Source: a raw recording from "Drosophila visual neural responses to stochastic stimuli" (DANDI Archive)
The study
The authors alter ion channel expression in single cell types of the fly motion-detection circuit and image the direction-selective T4 (light edges) and T5 (dark edges) neurons, to ask how input timing sets the speed tuning of motion detection.

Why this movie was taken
It is one of many recordings in the collection, not chosen for what it shows, so it may be uneventful. Going by its label, it is a genetic control: a female carrying the slo (slowpoke potassium channel) overexpression transgene with no target cell type. The optic lobe of the living fly is imaged; T4 and T5 express GCaMP6f (brighter when calcium rises). Left panel: fluorescence, fixed contrast. Right panel: dF/F against each pixel's 25th percentile in this clip, -72.2% (black) to +597.3% (white). The session included sine-wave gratings, but what was shown during this clip is not stored. The clip covers 0 to 59.69 s (195 frames, each averaging 4 raw frames; times assume 13 Hz, though the series header says 3 Hz). Stored frames appear already motion-corrected; 72 raw frames were moved back, so black margins and jumps can occur. Horizontal stripes or uniform flicker are probably stray stimulus light. Scale not recorded; orientation may be rotated or mirrored.

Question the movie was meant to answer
When and where does calcium change in T4 and T5 neurons of a control fly during a visual stimulus session?

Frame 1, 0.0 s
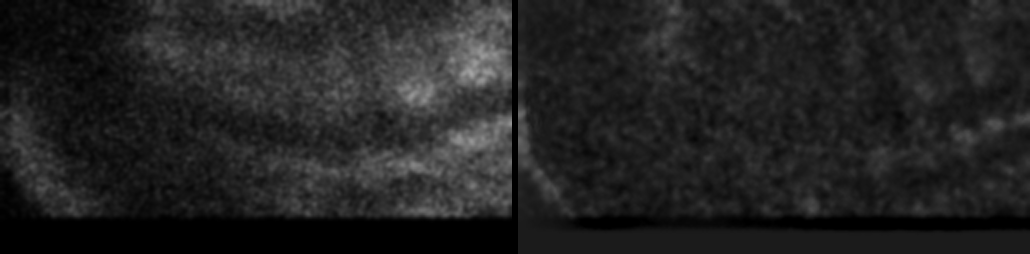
T4 and T5 neurons are the first strongly direction-selective cells in the fly's motion pathway. From other work, T4 dendrites in medulla layer 10 compare light-edge signals from neighbouring points in visual space, and T5 dendrites in the first lobula layer do the same for dark edges. The inputs differ in position and timing, so motion one way drives a cell strongly while the opposite way drives it weakly. The axons of both types then sort into four lobula plate layers, one per preferred direction. slo encodes a calcium-activated potassium channel that helps repolarise neurons. With no cell type driving it here, the transgene should be silent, so this fly should show normal input timing and speed tuning.

GCaMP6f marks curved bands of neuropil separated by dimmer gaps, with patchy brighter spots toward one end that are probably clustered terminals or dendrites. I cannot assign the bands to layers with confidence. The neurons seem near resting calcium: dF/F is low and grainy almost everywhere, so the bright bands mostly reflect where labelled processes and indicator are dense. The slightly raised dF/F along one band and at the far curved edge could be weak activity, but thin signals along borders also arise from small brain shifts.

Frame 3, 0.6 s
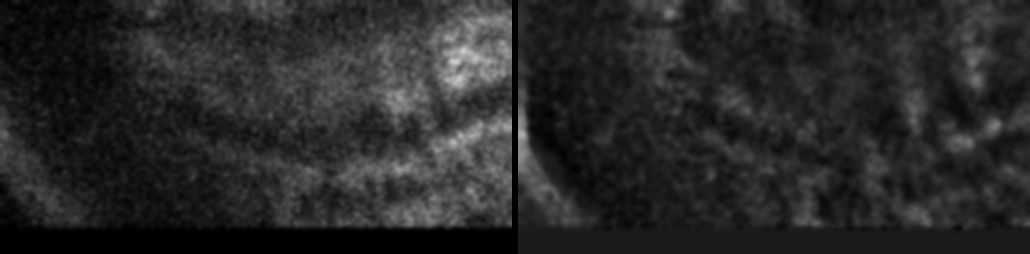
T4 or T5 processes in the densely labelled cluster probably show a brief calcium rise while the whole brain slides in the field. The cluster brightens sharply by 0.3 s and has already lost nearly half of that gain by 0.6 s. The rise remains when the tissue's offset is allowed for, and the part of the lower band near the cluster end brightens a little with it. A transient at the very start could be the response to the stimulus screen or the scanning laser coming on. Two of four other flies in this collection also brighten at 0.3 s, which makes a chance refocus less likely, although texture here sharpens too.

Most of the other apparent change cannot be credited to calcium. The far curved edge slides outward and leaves a rim of raised dF/F with a dark flank on its inner side, the paired signature of displaced tissue, so it is probably not active. Similar patches along the band borders have the same cause. Muscle contraction or struggling may drive the shift. No direction-selective response can be identified yet.

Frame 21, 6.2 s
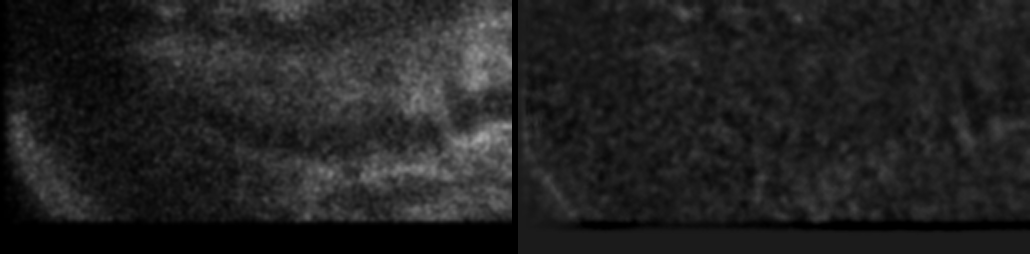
T4 and T5 show no clear population calcium response here, and most of the raised dF/F reflects where the brain sits. The cluster's opening rise clears by about 1.5 s. The patchy dF/F left in the cluster and along the neighbouring band's border lasts until about 5.5 s, but it disappears once the tissue's outward offset is allowed for, so it is displacement. By 6.2 s the tissue is back near its usual alignment and all these signals fade together, which fits realignment better than neurons clearing calcium. The black side margin that appears then suggests that motion correction made at least part of the shift, so the brain itself need not have moved back.

The exception is a few compact spots in the lower band. One stretch brightens at 4.6 s and the stretch next to it, toward the cluster, at 5.2 s; both are gone by 5.5 s. They survive alignment, so brief calcium entry in a few columns' terminals or dendrites is likelier than sideways drift, although focus could contribute. Stray background light is steady throughout, which gives no sign of a stimulus edge driving them.

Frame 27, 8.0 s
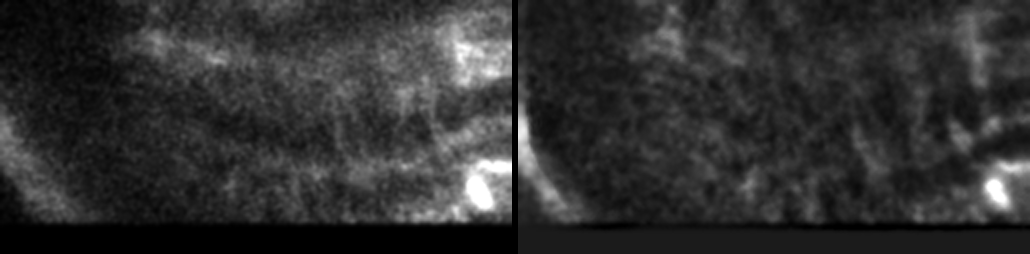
T4 or T5 processes in several places now raise calcium almost together, probably as the stimulus screen begins to brighten. A small spot appears in the lower band at 7.7 s, and by 8.0 s a compact oval body and the arc above it are intensely bright. The outer cluster group, a strip of the upper band and the thinner lower band rise within the same 0.6 s, and the brightest part of the upper strip lies nearer the curved edge at 8.0 s than at 7.7 s. Faint background over the dim tissue steps up too, as stray stimulus light would.

Sideways movement cannot explain the body: from 0.6 to 5.5 s the same tissue lay in view under a similar offset and was dark. A shift in depth remains possible, because the lower band blurs and fine fibres emerge across the gap at 8.0 s, and a labelled soma or thick neurite coming into focus could add to the brightness. GCaMP6f can rise this fast. Before this, the curved edge's rim returns at 6.5 s, vanishes at 7.4 s as the black margin reappears, then returns, which supports the realignment explanation for that edge.

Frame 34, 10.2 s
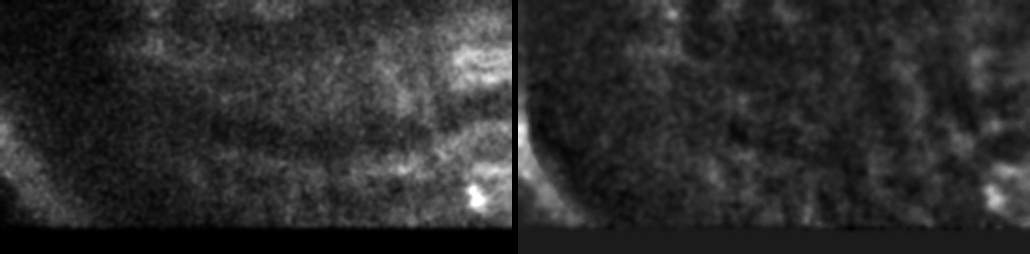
Several groups of T4 or T5 processes hold their calcium up together and let it fall slowly. The bright body and the arc above it stay in place and fade from 8.3 to 10.2 s, the arc losing about two fifths of its dF/F and the body about a quarter. The outer cluster group and a patch in the thinner lower band, far from the body, remain raised and decline over the same two seconds, so this is not one odd neurite. GCaMP6f unbinding alone is usually faster than this, so the cells are probably still being driven, or calcium is clearing slowly. Faint background light continues to climb, which fits a screen that is still getting brighter.

Tissue movement is a weak explanation for the fade. The fine fibres across the gap and the upper band's bright strip are mostly lost within about a second, as in a refocus, while these groups dim more slowly and the curved edge's displaced rim persists. Slow drift in depth remains possible. From about 9.5 s the body resolves into two touching lobes, making a single soma less likely than neighbouring neurites or terminals. No front advances along either band.

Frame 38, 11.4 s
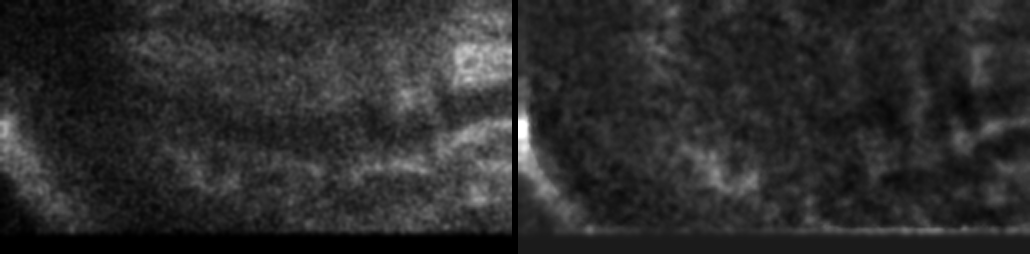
The bright two-lobed body loses most of its remaining calcium. Its dF/F more than halves between 10.2 and 11.1 s, the strip just above fades alongside it, and by 11.4 s both barely stand out from neighbouring processes. The whole decline takes about three seconds, longer than GCaMP6f unbinding alone usually needs, so calcium probably stayed raised before it cleared. The outer cluster group fades over the same period.

The thinner part of the lower band, far along from that body, now brightens again. This stretch never fully settled after 8.3 s; its weak patches at 10.8 and 11.1 s become an elongated, roughly twice as strong patch at 11.4 s, visible in both raw fluorescence and dF/F and still present when the tissue's offset is allowed for. A run of neighbouring T4 or T5 processes rising together is what a moving edge or grating would produce as it reaches their columns. One frame cannot show whether the activity will travel, and the tissue edges also shift slightly at 11.4 s.

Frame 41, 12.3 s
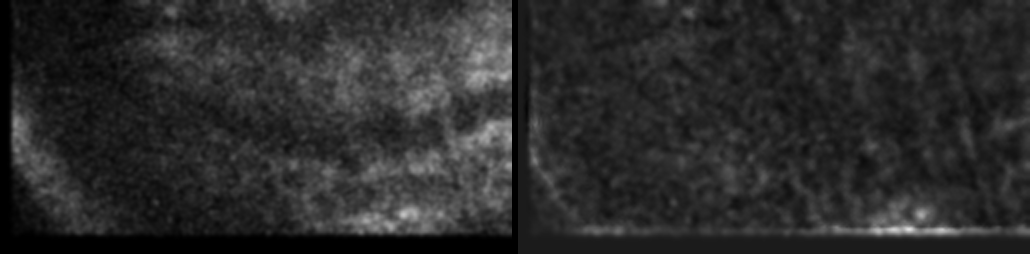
A wave of calcium passes through neighbouring T4 or T5 processes along the lower band, the clearest sign of visual motion so far. The active patch starts in the thinner part of the band, toward the curved edge, and advances toward the cluster end: its first part fades by 11.7 s as spots farther along brighten, the front is farther still by 12.0 s, and by 12.3 s a broad, bright stretch glows beside the cropped border, in raw fluorescence as well as dF/F. It covers about a third of the imaged width in 0.9 s, and most stretches brighten and dim again within several hundred milliseconds, plausible for GCaMP6f.

The lobe maps visual space, so an edge crossing the fly's view should excite columns in sequence like this. A single front fits an edge better than a fine grating. The background over dim tissue has climbed since 7.7 s, as stray light would if a light edge were filling the screen, so T4 is the likelier source; stimulus identity is not stored. Four other flies in this collection show a front the same way near 12 s, which makes a focal drift very unlikely. The front also travels much farther than the tissue shifts. The curved edge's rim collapses at 12.3 s through realignment.

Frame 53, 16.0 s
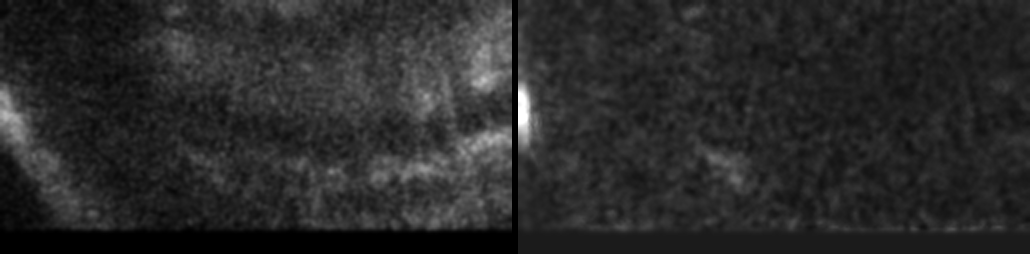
The travelling front completes its passage, and the T4 or T5 processes behind it clear their calcium. At 12.6 s a bright spot in the tissue lies still farther toward the cluster end, by 12.9 s only a trace is left, and the stretch is near baseline by 13.5 s. Such quick clearance fits a brief rise followed by GCaMP6f unbinding. The line along the cropped border outlasts the tissue signal until about 15.4 s and is a margin effect, separate from the wave.

No second front follows for about three seconds, which argues against a continuously drifting grating. The stray background light stays high during this silence, so a bright screen alone does not drive these cells; they respond when an edge moves, as expected for T4.

By 16.0 s, a small elongated patch brightens in the thinner part of the lower band, toward the curved edge, in dF/F and faintly in raw fluorescence. It could be a few columns responding briefly, but one frame cannot show that. The curved edge's much stronger dF/F reflects tissue sliding outward across the frame margin.

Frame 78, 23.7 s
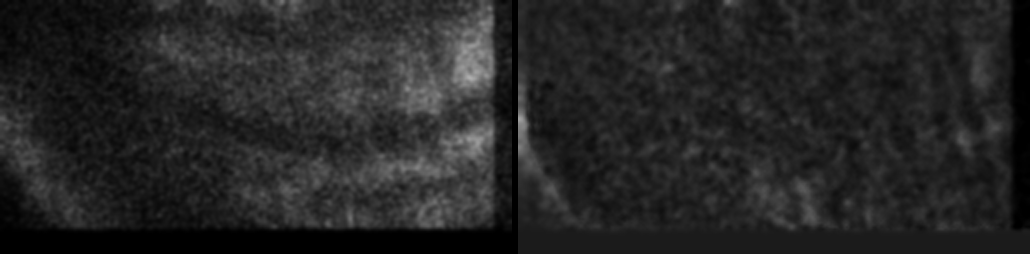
T4 and T5 processes spend most of this interval near resting calcium, while the stray background light stays high until about 20 s and then falls. The elongated patch seen in the lower band at 16.0 s is only a faint trace in the same place at 17.2 s and is gone by 18.5 s. It does not visibly travel, so a brief response in a few columns or a small focal change would both fit. The bands then stay quiet through 22.5 s, so neither steady brightness nor the first part of the dimming drives them here.

At 23.7 s, patches brighten in the lower band near the cropped border, with weaker ones by the densely labelled cluster. The tissue shifts and blurs at the same moment, and the curved edge again shows a bright rim with a dark flank. Allowing for that shift, the signals by the cluster disappear but the lower-band patch remains, so local calcium entry is likely there. With the screen apparently darkening, a dark edge reaching these columns could be starting to drive T5.

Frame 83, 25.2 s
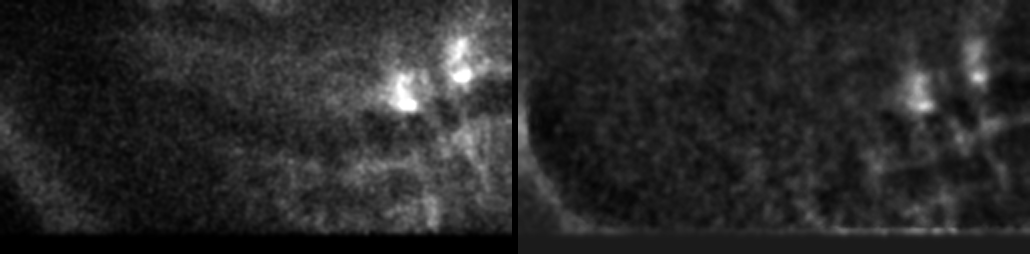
A second wave of calcium runs through the T4 or T5 processes, now in both bands. In the lower band the patch advances toward the cluster end at every step from 24.0 to 24.9 s, covering about a quarter of the imaged width, the same direction as the front at 11 to 12 s. In the band above the gap, a faint patch at 24.6 s is followed by the nearer cluster group, which becomes bright at 24.9 s, and then by the outermost group, whose main rise comes at 25.2 s. The outermost group's earlier gain at 24.0 s is small and arrives as the texture sharpens, so refocusing may explain it. Each group is brightest at the end facing the gap. Their dF/F is moderate partly because their baseline is high.

Two bands excited in step, each in column order, are what a moving edge would produce, and a shift of the whole tissue would not. The stray background light falls through this period, so a dark edge and T5 are the likelier pair this time; the stimulus itself is not stored. Fine streaks between bands and the curved edge's rim still largely reflect displacement.

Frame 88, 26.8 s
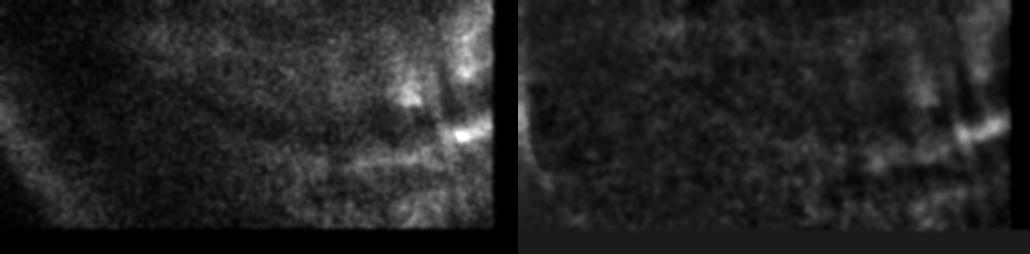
The calcium wave reaches the end of both bands, and the T4 or T5 groups in the cluster begin to clear. Both groups peak near 25.5 s, then fade in place, each keeping its brightest point at the gap-facing end until 26.2 s. An oblique thin process across the lower band also lights up at 25.5 s, probably a neurite of the active cells. The steep drop at 26.5 s coincides with blurring and realignment, so movement exaggerates it. Yet the groups stay dim when texture sharpens at 26.8 s, which supports calcium clearing after about two seconds of elevation.

Meanwhile, the facing edge of the lower band, directly across the gap from the outer group, brightens as a spot at 25.8 s, is most intense at 26.2 s and forms an elongated strip by 26.8 s. The rise begins before the realignment and remains when the tissue's offset is allowed for, so it is probably calcium entry. Since the lower band's own front was heading for this end, one dark edge reaching the same part of visual space in both bands explains it more simply than a handover between layers or a change in motion direction.

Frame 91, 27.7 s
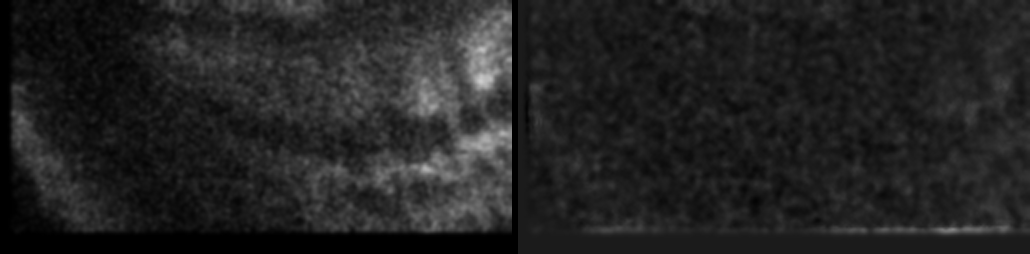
The T4 and T5 processes finish clearing the second wave, and by 27.7 s dF/F is almost flat through both bands. The strip on the lower band's facing edge stays intense at 27.1 s and then drops sharply at 27.4 s as the tissue blurs and realigns. Its dark dF/F flank at 27.1 s, the thin line extending toward the curved edge and the rim on that edge show that displacement shapes part of what is seen. When the offset is allowed for, the line along the band disappears but the strip's bright end remains, so calcium was still raised there. The blurring probably hastens its apparent loss.

Both cluster groups remain visible at 27.7 s with little dF/F, the outer one still brightest at its gap-facing end, so that pattern partly reflects dense labelling at rest. Stray background light has by now stopped falling and sits at its low level. With no further change of the screen, the neurons fall silent, as motion detectors should when nothing moves.

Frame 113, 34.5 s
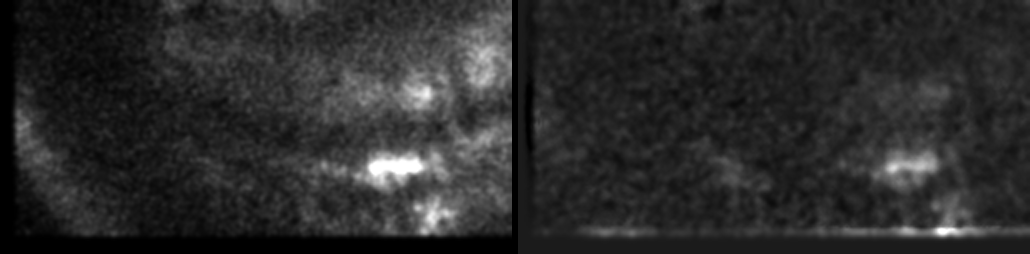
A third wave of T4 or T5 calcium begins, and it runs the opposite way. After about five seconds near rest, the outermost cluster group rises from 32.9 s and peaks at 33.8 s, its neighbour peaks at 34.2 s with a bright gap-facing spot, and the lower band lights up beside them. By 34.5 s an intense strip there has moved on toward the curved edge. The strip stands out in dF/F without a dark flank, and the curved edge shows little rim, so calcium entry is much likelier than sideways movement. A second patch nearer the cropped border brightens in the tissue too, though the line along the border itself is an edge effect. A weak patch in the thinner lower band is raised from 33.2 s.

The order, outer group, neighbour, then columns nearer the curved edge, reverses that of the waves at 11 to 12 s and 24 to 25 s. Stray background light climbs from about 32.6 s, so a light edge moving the other way, driving T4, is the best guess. The neurons excited may differ in preferred direction from those active earlier, but layers cannot be assigned here.

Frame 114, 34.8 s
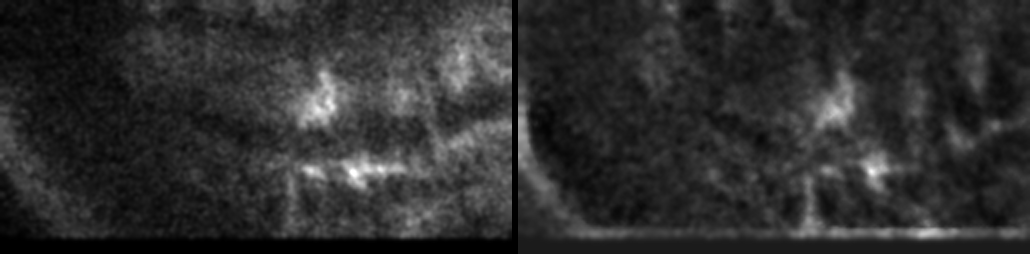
The wave moves on toward the curved edge in both bands, although the optic lobe jolts at this moment. The curved edge, both cluster groups and the lower-band strip all shift the same way, and the edge regains its dF/F rim. Fine processes also emerge, including one crossing the lower band and another spanning the gap, which suggests some change of focal plane or filling of neurites with calcium.

Allowing for the shift, the strip's trailing end near the cluster dims, its middle is still bright, and processes just beyond its leading end, toward the curved edge, have brightened. That is how activity passes to neighbouring columns, with GCaMP6f letting go behind the front.

A compact patch also appears in the band across the gap, where only weak signal lay before; its dF/F rises about fourfold in 0.3 s. Tissue displaced by a similar amount in the first five seconds showed no patch there, so calcium entry is likelier than movement, with refocusing a lesser possibility. It lies across the gap from the lower band's front, so one moving edge could be exciting matching columns in both bands.

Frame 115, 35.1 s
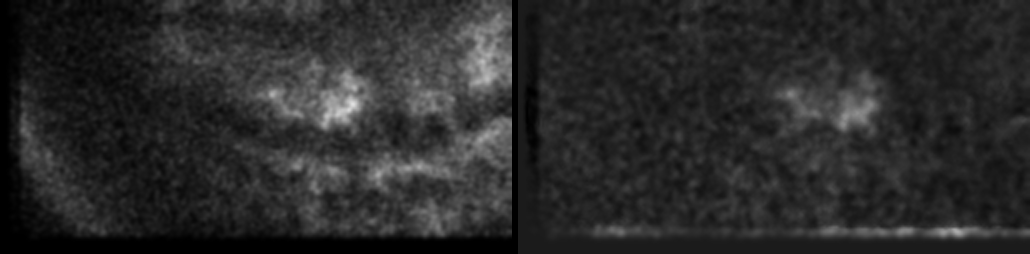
Neighbouring columns of T4 or T5 processes are being recruited in turn, toward the curved edge, in both bands. In the band across the gap, the compact patch keeps its shape and its raised dF/F after the tissue slides back into alignment, with the curved edge's rim gone and the rest of the band nearly flat. A second patch now joins it on the side toward the curved edge, where little signal lay before. This is real calcium entry, since a patch created by the jolt should have faded with the other displaced signals.

The lower-band strip loses most of its dF/F in the same 0.3 s, while weaker activity appears farther along, toward the curved edge. The thin process crossing that band vanishes. Calcium clearance and a return to the usual focal plane probably both contribute. The two bands thus keep step rather than one handing activity to the other, which fits a single moving edge sweeping across matching columns.

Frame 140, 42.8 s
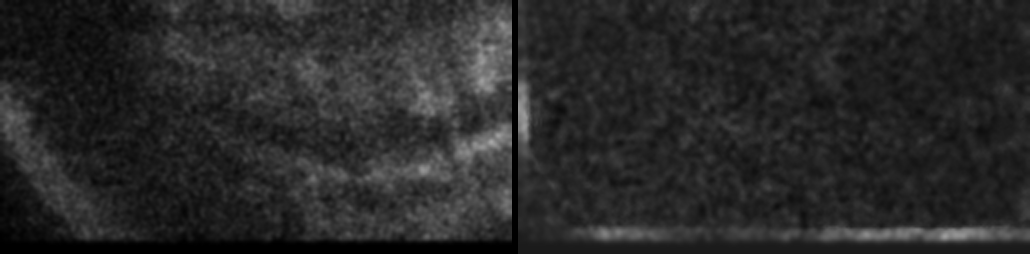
The third wave of T4 or T5 calcium finishes its sweep, and both bands then rest. At 35.4 s the patches above the gap are fading while a new spot lights up in the thinner lower band, and by 35.7 s it has spread toward the curved edge; all are gone by about 36.3 s. The crossing from the cluster end to this thin part took about 1.5 s, similar in pace to the earlier waves but in the opposite direction. The loss in place fits calcium clearance and GCaMP6f unbinding, as the tissue barely moved.

From 37.5 to 42.8 s dF/F stays almost flat through both bands, apart from a faint, diffuse spot in the band above the gap near 42.2 s. The curved edge drifts outward and regains its rim at the margin, so gradual drift does not create compact patches here. The lower band's facing edge looks sharper at 42.8 s without a dF/F rise, so it probably reflects dense resting label. Stray background light stays high throughout, so the screen is probably bright but still; these neurons need moving edges, not steady light.

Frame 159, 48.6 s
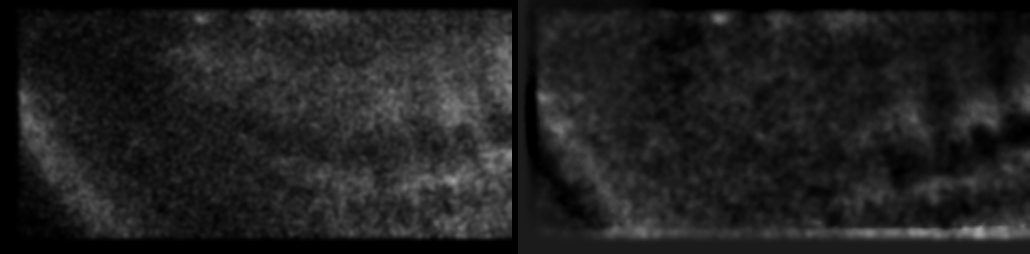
T4 and T5 processes stay mostly near resting calcium, apart from two brief local brightenings, before the tissue shifts strongly at 48.6 s. In the band above the gap, a spot already faint at 42.8 s becomes a compact patch at 43.7 s with weakly raised dF/F and is gone by 44.6 s. The lower band's facing edge, near the cluster end, then gains an intense spot at 45.5 s, along with a thin oblique process across the gap, and both are lost by 46.8 s. Neither coincides with a large sideways shift, so brief calcium entry in a few terminals or dendrites is plausible, although the thin process makes refocusing a real alternative. Stray background light begins to fall at about the time of the second spot, as when a dark edge enters the screen, yet no front follows here; the columns in this plane may lack that edge's direction, or blur may hide them.

At 48.6 s the curved edge, cluster and lower band all shift together, and blur. The curved edge's dF/F flank is now dark on its outer side, opposite to earlier, showing inward displacement. The bright dF/F patches along both bands also have dark flanks and vanish when the offset is allowed for, so they are movement rather than a coordinated visual response.

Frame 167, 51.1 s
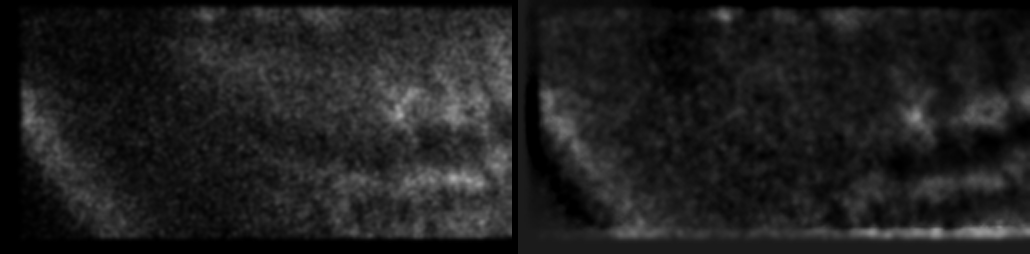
A small group of T4 or T5 processes in the band above the gap is probably raising calcium while the tissue around it stays displaced. No compact spot stands out there at 48.9 s. One appears at 49.5 s, softens with the surrounding texture at 49.8 s, returns by 50.2 s, and by 51.1 s is brighter, with an arm extending away from the gap and raised dF/F. The curved edge keeps its dark outer flank throughout, so the sideways offset barely changes and cannot explain this growth. The branched shape could be calcium filling connected neurites or neighbouring terminals, although the softening at 49.8 s shows that focus still wavers and may sharpen it.

Neighbouring dF/F patches in both bands persist beside dark flanks, which supports the displacement reading at 48.6 s. The lower band's facing edge has one bright spot until 50.2 s, then forms a more even strip by 51.1 s with only modest dF/F, so a response there is uncertain. No advancing front links the two bands.

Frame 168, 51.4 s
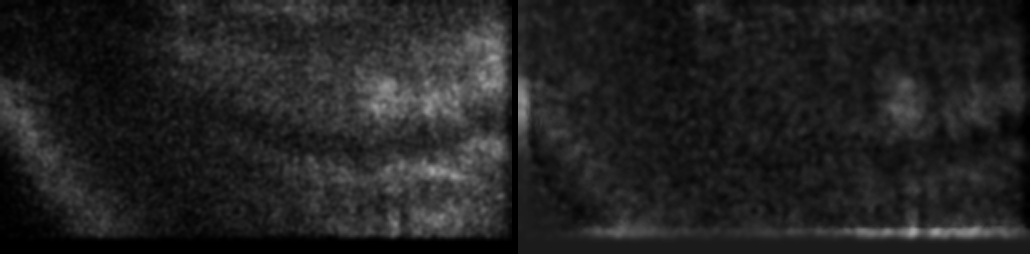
The small group of T4 or T5 processes in the band above the gap is still gaining calcium as the tissue slides back toward its usual alignment. The curved edge returns outward within 0.3 s and loses its dark outer flank, and the patches along the rest of both bands flatten in dF/F. This confirms that much of the apparent signal since 48.6 s was displacement. The group moves with the tissue, and its dF/F rises further when the offset is allowed for, which sideways movement cannot produce.

Its branched outline gives way to a broader, softer oval. The surrounding texture blurs too, so a change in depth probably hides the separate neurites, although calcium spreading to neighbouring terminals could also widen it. The lower band's facing edge remains bright in raw fluorescence with almost no dF/F, so it is mainly dense resting label, and the possible response there loses support. Activity seems confined to a few neighbouring columns, with no front visible in this single step. Stray background light is by now at its low, steady level, so nothing suggests that a moving edge is driving them.

